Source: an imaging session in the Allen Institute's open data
# A motor cortex neuron earns water with bursts it already had, and a slow cell tends to fire in its pauses

For half an hour, one neuron near the top of a mouse's motor cortex controlled the approach of a water spout. It came to the job with habits. Before the first trial it already burst together with six other cells, often enough to have won most trials unaided. For much of the task it burst more often, but its bursts outlasted their purpose, and about four fifths of its activity fell at times when it could earn nothing.

The surprise was a second cell, which had no control over the spout. It switched on abruptly, stayed on for about ten seconds, and tended to be active when the controlling neuron was quiet. Then, a few minutes after the task was made harder, it fell silent for more than three minutes while the controlling neuron went on bursting. This patch of cortex thus carries signals that outlast a trial, although their effect on success is uncertain.

## The circuit and the experiment

Layer 2/3 of motor cortex is a network of interconnected cells that combines sensory and other long-range input and drives the deeper output layers. A brain-computer interface lets the experimenter decide exactly which of its cells matters for reward. In a study of this kind of task, mice raised the activity of the chosen "conditioned neuron" within tens of trials while most other cells changed little (Daie and colleagues, bioRxiv, 2026).

Here, 24 hand-picked cells were imaged 120 micrometres deep in the primary motor cortex of a head-fixed female mouse, five and a half months old. She carried a calcium indicator targeted to glutamatergic neurons through the VGLUT2 gene. She had also received a virus carrying a second indicator that can label any neuron, so the cells are probably, but not certainly, excitatory. Activity is given as the percentage rise in fluorescence above baseline, and includes some background light from surrounding tissue. A cell is called active when that rise exceeds 80%.

Each trial began with the spout withdrawing, followed 0.18 s later by a tone. The brighter the conditioned neuron became, between a threshold just above baseline and a ceiling, the faster the spout stepped back towards the mouth. If it covered 6 mm within 10 s, a lick released water. After a reward, the next trial waited until the neuron had gone quiet, and began about two seconds later.

The session had nearly four minutes of rest without trials, an easy block of 75 trials, and a hard block of 91. In the hard block the ceiling was raised, so that the same brightness moved the spout only about 55% as fast. Applying these rules to the neuron's recorded activity reproduces the outcome of 162 of the 166 trials, which confirms that this cell was in control.

## The conditioned neuron already belonged to an ensemble

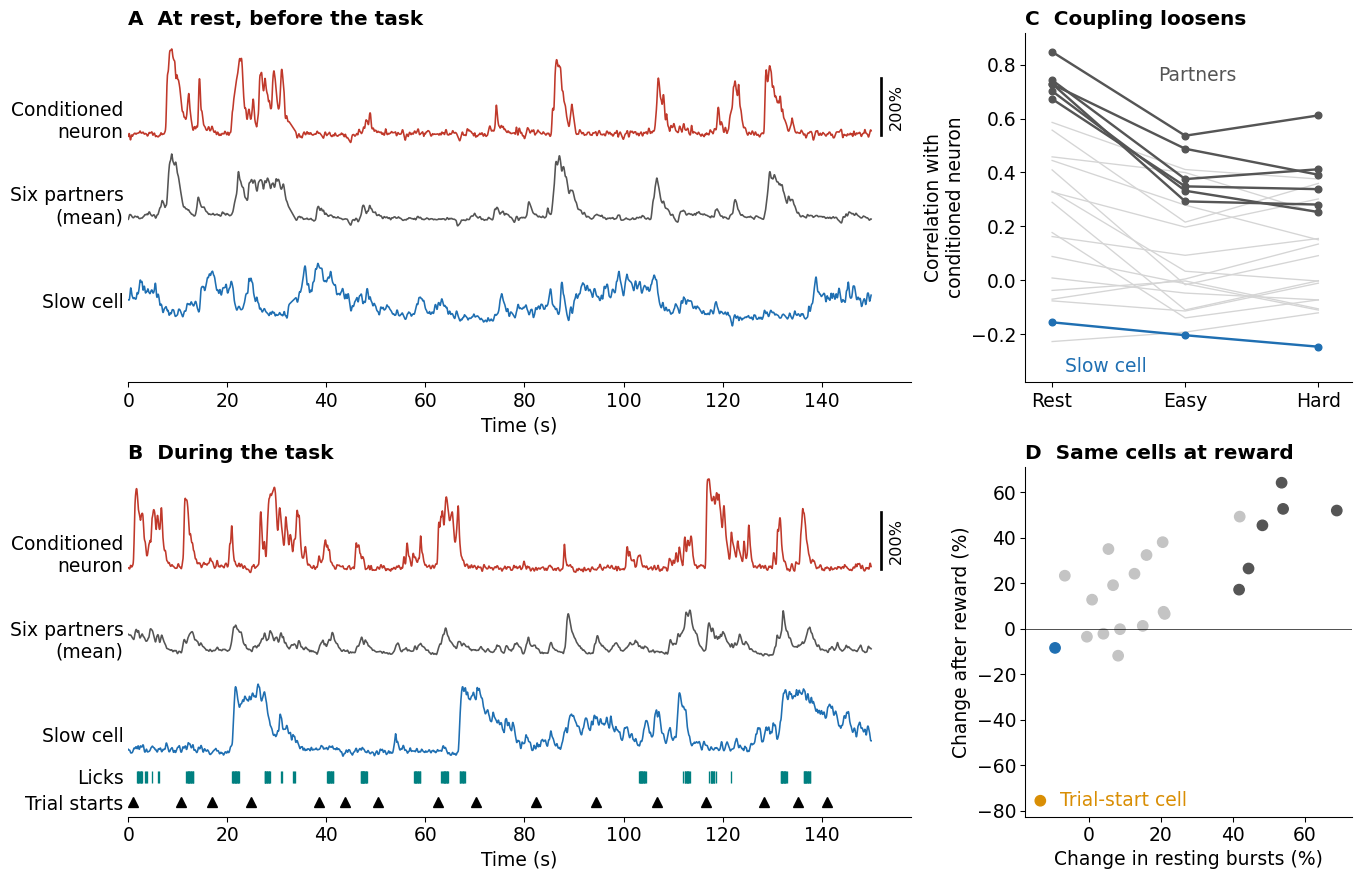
At rest the conditioned neuron produced 16 bursts, about four a minute. A typical burst lasted 2 s and tripled its brightness. Six of the other 23 cells, called its partners here, rose and fell with it most closely (panel A). Their correlations with it ranged from 0.67 to 0.85, against 0.14 for the median pair of cells. Shared background light is unlikely to be the whole explanation: discounting the most background-like signal in the field lowered the mean correlation only from 0.74 to 0.58.

The cells that joined these resting bursts were largely those that later responded while the mouse drank (panel D; correlation 0.73 across cells). Much of what looks like a reward response was therefore a pattern the circuit could produce without water. The wider arrangement also lasted. The pattern of which cells correlated with which was much the same at rest as in the easy and hard blocks (correlations of 0.83 and 0.86).

The ensemble did loosen during the task (panels B and C). The conditioned neuron's mean correlation with its partners fell from 0.74 to 0.39, and no stretch of the task as long as the rest period exceeded 0.54. This need not mean that learning singled the neuron out. The partners also loosened from one another, from 0.74 to 0.48, and most of the drop was present within the first three minutes. The resting value itself depends on a few large events, and was 0.82 in one half of the rest period and 0.59 in the other.

The likeliest source of the ensemble is common input tied to movement. Resting bursts coincided with small shifts of the brain (correlations of 0.2 to 0.4, depending on direction), as expected if the mouse was moving. Movement signals are known to be widespread in the mouse brain and strongest in motor regions ("Brain-wide analysis reveals movement encoding structured across and within brain areas", Nature Neuroscience, 2025). A reasonable guess is that the resting mouse moved several body parts at once, and that the task separated these movements in time.

## A slow cell takes turns with the conditioned neuron

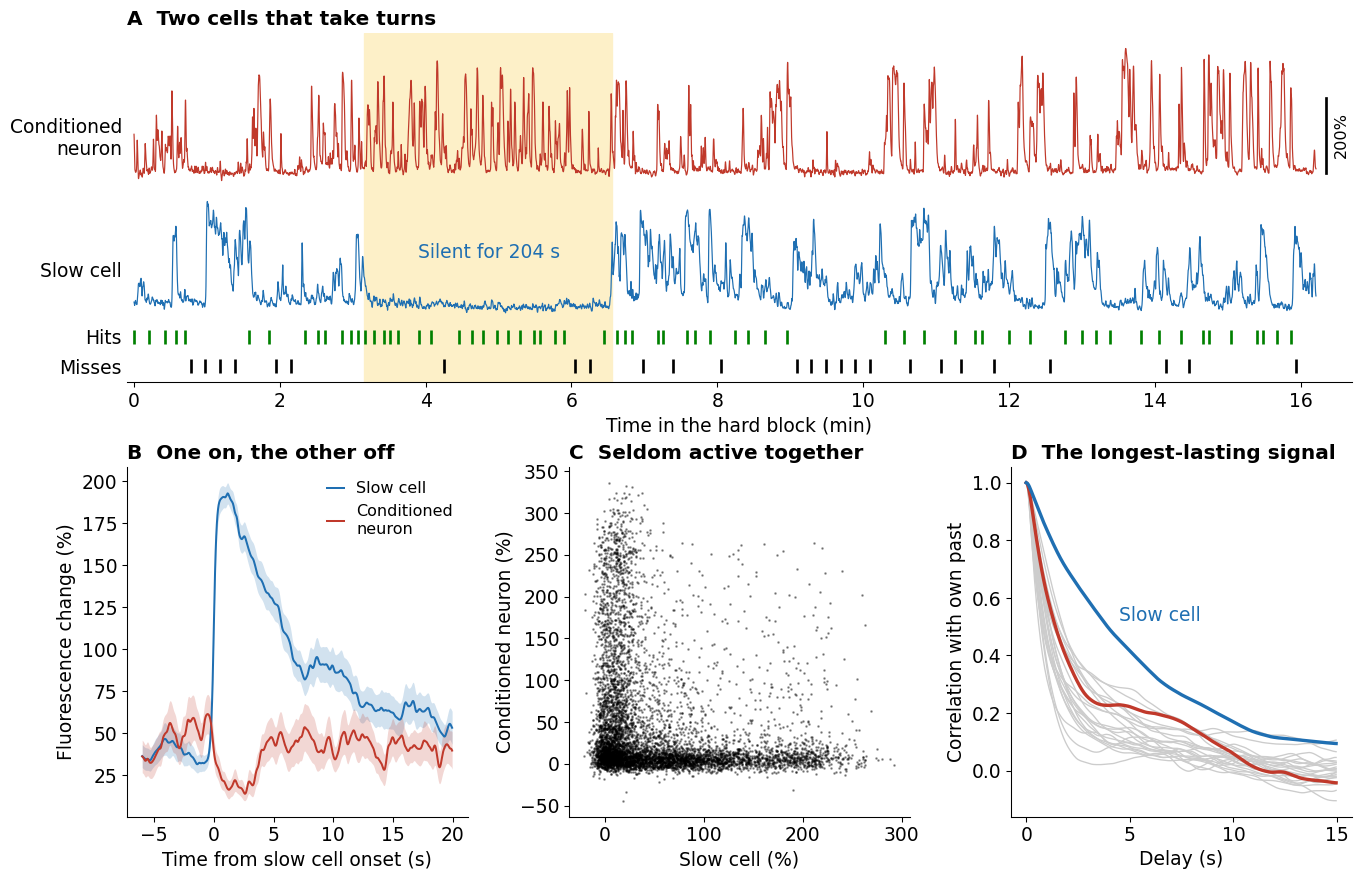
One cell worked on a slower timescale than all the others. Its activity stayed correlated with its own past for 5.7 s, compared with 1.6 s for the median cell and 2.7 s for the next slowest (panel D). It switched on abruptly 37 times during the task, nearly tripling in brightness, and stayed elevated for a median of 9.7 s and as long as 38 s. A sluggish indicator does not account for this, because on 30 occasions the same cell lost more than half its signal within one second. It probably kept firing through these episodes.

This slow cell and the conditioned neuron were seldom strongly active together (panel C). The conditioned neuron was active 29% of the time when the slow cell was quiet, and 9% of the time when the slow cell was active. The alternation was loose, since the slow cell filled only about a third of the time in which the conditioned neuron was inactive. Their correlation was −0.20 in the easy block and −0.25 in the hard block, more negative than any obtained by sliding one record against the other in time. Accounting for measured brain motion barely changed it. The same tendency appeared at rest, although that period was too short to establish it.

When the slow cell switched on, the conditioned neuron fell from an average of 55% above baseline to 19% (panel B). Six other cells rose at that moment, so the switch was an event in the wider circuit. The conditioned neuron recovered in about four seconds, while the slow cell was still elevated.

The slow cell may have given some warning of failure. The mouse succeeded on 56% of the third of trials that began with this cell most active, and on 79% of the rest. That link is only suggestive. It could arise by chance in a search among 24 cells, and the slow cell added little once the conditioned neuron's own recent activity and the previous outcome were known.

One guess is that the slow cell reports a held posture, such as a resting position of the forelimb, that is incompatible with whatever drives the conditioned neuron. Another is that the two cells belong to groups that suppress each other through local inhibitory neurons. Nothing here shows that one acts on the other.

## For three minutes the slow cell fell silent

About three minutes into the hard block, the slow cell stopped for 204 s (panel A, shaded). Its next longest silence within a block was 43 s. It had not simply drifted out of view. The estimated focus differed by less than half a micrometre from the periods on either side, and the cell returned abruptly at full strength.

During the long silence the conditioned neuron was active about 30% of the time, against 24% for the hard block as a whole. It burst ten times a minute, and the mouse won 17 of 20 trials. Yet the neuron had not entered a new state along with the slow cell. In the preceding three minutes it was already bursting eight times a minute, and was already only weakly tied to its partners (correlation 0.19, against 0.26 during the silence and 0.43 afterwards). Nor did it need the silence to do well. In the last 204 s of the block, with the slow cell firing again, it was active 29% of the time and the mouse won 13 of 16 trials.

This was a single episode, noticed after the fact, and its success rate cannot be told apart from the 68% in the rest of the block. It shows that a cell normally active several times a minute can drop out for minutes while the task carries on. One guess is that the mouse gave up a posture for a while and then resumed it. The timing does not prove that the harder rule was the cause.

## Old bursts did most of the work, and the harder rule mainly cost time

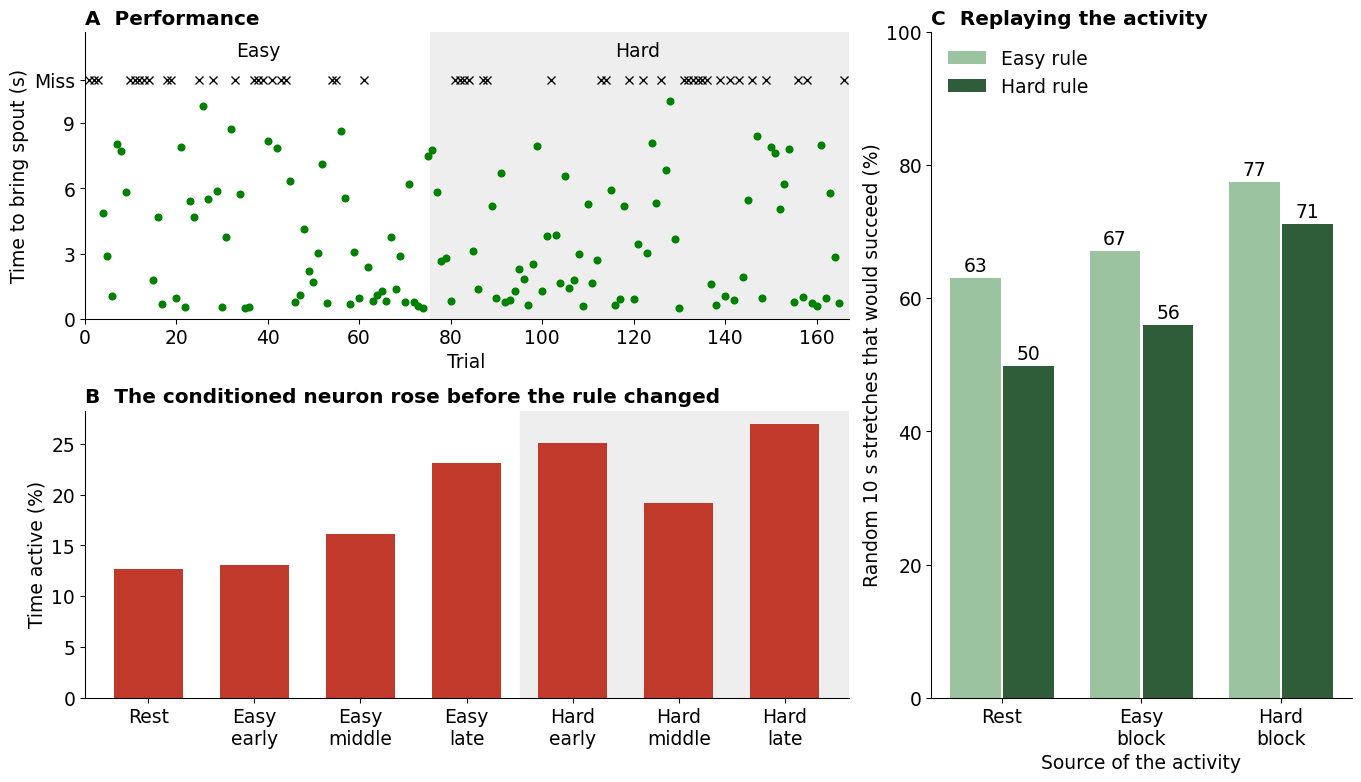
Performance improved during the easy block (panel A). The mouse won 14 of the first 25 trials and 22 of the last 25, and the median time to bring in the spout on successful trials fell from 4.7 s to 1.3 s. The conditioned neuron was active 13% of the time at rest, 13% in the first third of the block and 23% in the last third (panel B), although it varied so much from minute to minute that this rise alone could be chance. Over this block its bursts became more frequent, from about five to eight a minute, without becoming taller. Its baseline brightness held steady. Its increase was the third largest among the 24 cells, so it was prominent but not unique.

The starting point was already high. Under the easy rule, 63% of randomly chosen ten-second stretches of resting activity would have brought the spout in (panel C). This is partly by design, since experimenters in this task choose an active cell and set the rule from its resting activity (Daie and colleagues). The real success rate over the easy block was 71%. A good success rate alone is therefore weak evidence of learned control.

The mouse also won 71% of trials in the hard block. That could be read as compensation, since easy-block activity would have succeeded only 56% of the time under the hard rule. But the necessary rise had come before the rule changed. Counting activity that ran on past the real rewards, the last 25 easy trials would have given 20 wins under the hard rule. The neuron was hardly more active in the hard block (24% of the time) than just before it (23%).

Both blocks yielded about four rewards a minute, but this average hides a step down from the end of the easy block, when the mouse was winning 88% of trials and six rewards a minute. The rule itself cost only about five of the 91 hard trials. It mainly cost time: successful trials took about 2.4 s when replayed under the hard rule and 1.4 s under the easy one.

The probable reason is that the neuron's output was close to all or none. A full burst was more than enough under either rule, and silence was useless under both. In a typical success, 11 of the 13 steps needed came in the final second. Reward may have made an existing action more frequent, although growing engagement could produce the same rise.

The bursts did change late in the session. Between the first and last thirds of the hard block they slowed from about nine a minute to five, while their typical peak grew from about 200% to 290%, the height of the tallest resting bursts. The raised ceiling favours tall bursts, so this might be an adjustment, but the success rate did not improve with it.

## The start of a trial gives one brief push

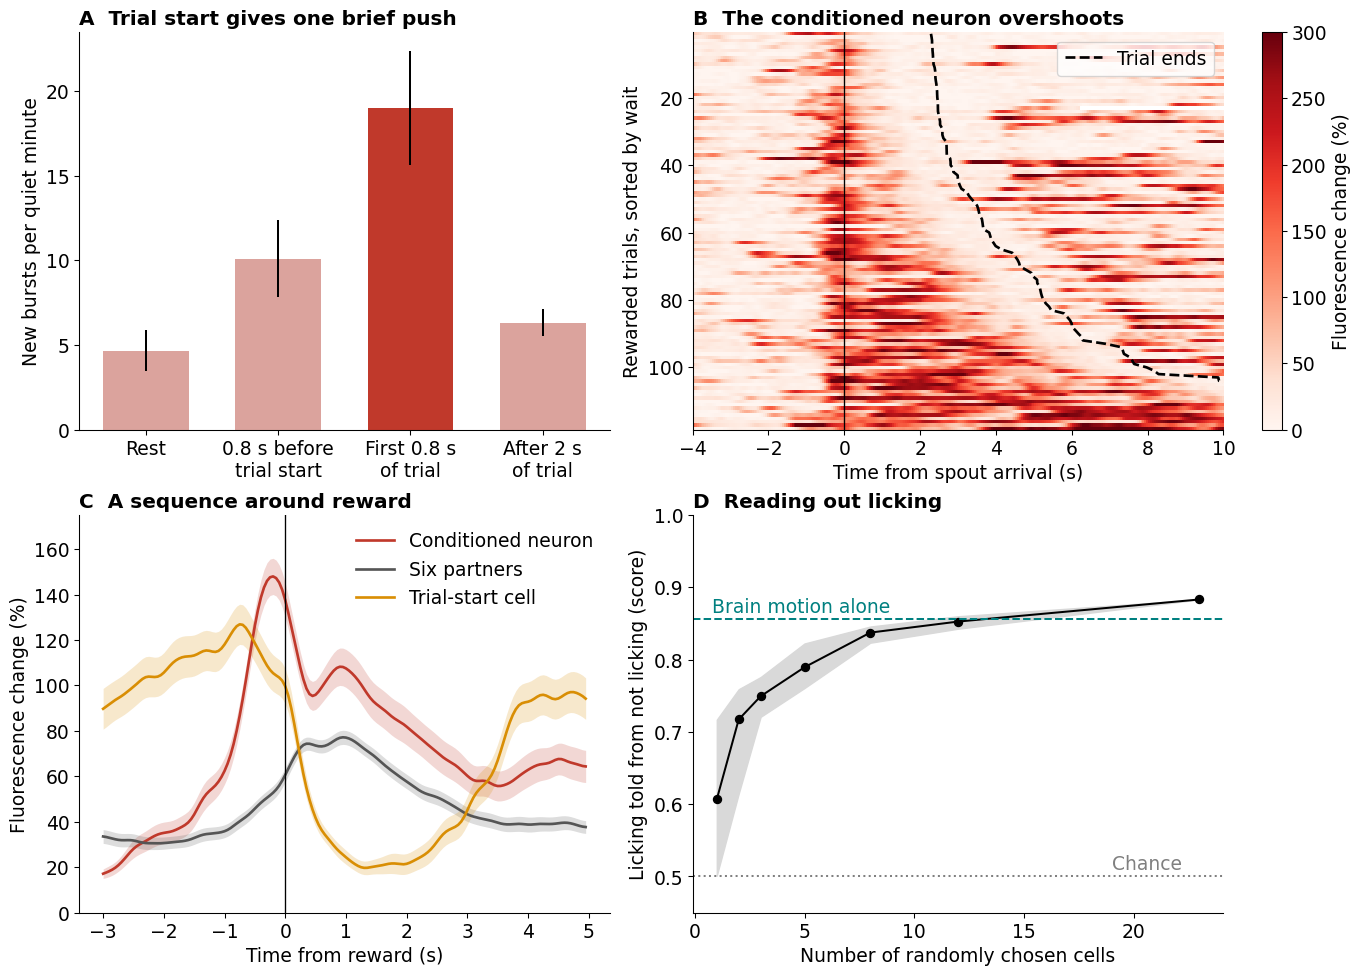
The quiet conditioned neuron began new bursts at about 10 a minute just before a trial, and at 19 a minute in the first 0.8 s (panel A). A burst began in that window on 38 of 164 trials, where chance predicts about 16. After the first two seconds the rate was down to 6 a minute, close to the 5 per quiet minute at rest. The neuron showed no sign of sustained drive while the mouse waited for the spout. If the opening push failed, the trial seems to have depended on the next spontaneous burst.

The push came on 31 of 117 starts after a reward and on 7 of 47 after a miss, a difference that could be chance. The spout also has farther to withdraw after a reward, which makes a stronger stimulus.

Eleven of the 24 cells rose at trial start. At least two began before the tone could have acted, one of them mainly after full withdrawals of the spout, which suggests that it sensed the spout's motion. The other, labelled the trial-start cell in the figures, gave the largest response, a rise of 46%. Sensory input from the spout and tone probably reaches this network quickly and only sometimes tips the conditioned neuron into a burst.

In the hard block the neuron more often had a head start. It was already elevated at 23 of 90 trial starts, compared with 7 of 74 in the easy block. Of these 30 trials, 60% were won within 1.5 s, against 20% of the others. This may be anticipation, or simply a result of more frequent bursting.

## The neuron keeps going after its job is done

The conditioned neuron did not stop when the spout arrived (panel B). Only 21% of its signal above the threshold for moving the spout fell in the periods when it could bring the spout closer, although those periods made up half of the task. Another 72% fell between the spout's arrival and the end of the trial. The fading of the indicator cannot explain episodes that went on for many seconds and included fresh peaks.

This had a cost, because the next trial waited for the neuron to fall quiet. The extra wait exceeded 2 s after 50 of the 118 rewards and once reached 16 s. It totalled 307 s, about a sixth of the task. The average wait did not shrink with practice, being 2.3 s in the easy block and 2.8 s in the hard one. Daie and colleagues likewise found that activity after reward lengthened the gaps between trials as mice learned.

Reward is not needed to explain the overshoot. When resting activity is replayed through the same rules, 82% of it falls after the imagined arrival of the spout. The neuron is active in bouts that last seconds, and the beginning of a bout is enough to finish a trial. The start of a trial had some influence over when a bout began, but there is no evidence that the mouse controlled when it ended.

## Drinking recruits most of the cells

The conditioned neuron peaked 0.2 s before the reward, as expected of the cell whose burst brought in the spout, and its closest partner peaked with it. The other five partners peaked between 0.2 and 1.5 s after the reward (panel C). In all, 16 of the 24 cells were more active during drinking than about two seconds before the reward, and two were less active. The trial-start cell dropped from more than 100% above baseline to about 20% and recovered over the following seconds. The cells' responses were nearly the same in both blocks (correlation 0.86), so this sequence probably reflects a stereotyped act of licking and drinking.

Failure left a much smaller mark. When a trial timed out, three cells rose by 13 to 19%, and the conditioned neuron did not respond.

Licking, which registered only when the spout was within reach, could be read out from a few cells (panel D). On a scale where 0.5 is chance and 1 is perfect, tested on separate stretches of the session, one random cell scored 0.61, five scored 0.79, and all 23 cells other than the conditioned neuron scored 0.88. The best single cell reached 0.84, so the information was highly redundant.

Brain motion alone scored 0.86, so this readout cannot by itself demonstrate a code for licking. The responses are still unlikely to be mere displacement of the image. Individual licks rippled the typical cell's signal by about 2%, whereas the partners rose by 17 to 63%, each with its own timing. Water, tongue movement and arousal arrived together, and their contributions cannot be separated.

## What this session leaves open

These are 24 selected cells in one mouse on one day, so the fractions do not describe motor cortex as a whole. Her earlier training is unknown, and limb movements and pupil size were not available. Work across many sessions has linked learning in this task to changed connections within motor cortex (Daie and colleagues). This session neither tests nor requires such changes. Its simplest reading is that the mouse made more use of a burst that the circuit could already produce. Tracking the forelimbs while the slow cell switches on, and stimulating that cell directly, would show whether it merely accompanies some of the conditioned neuron's pauses or helps to cause them.

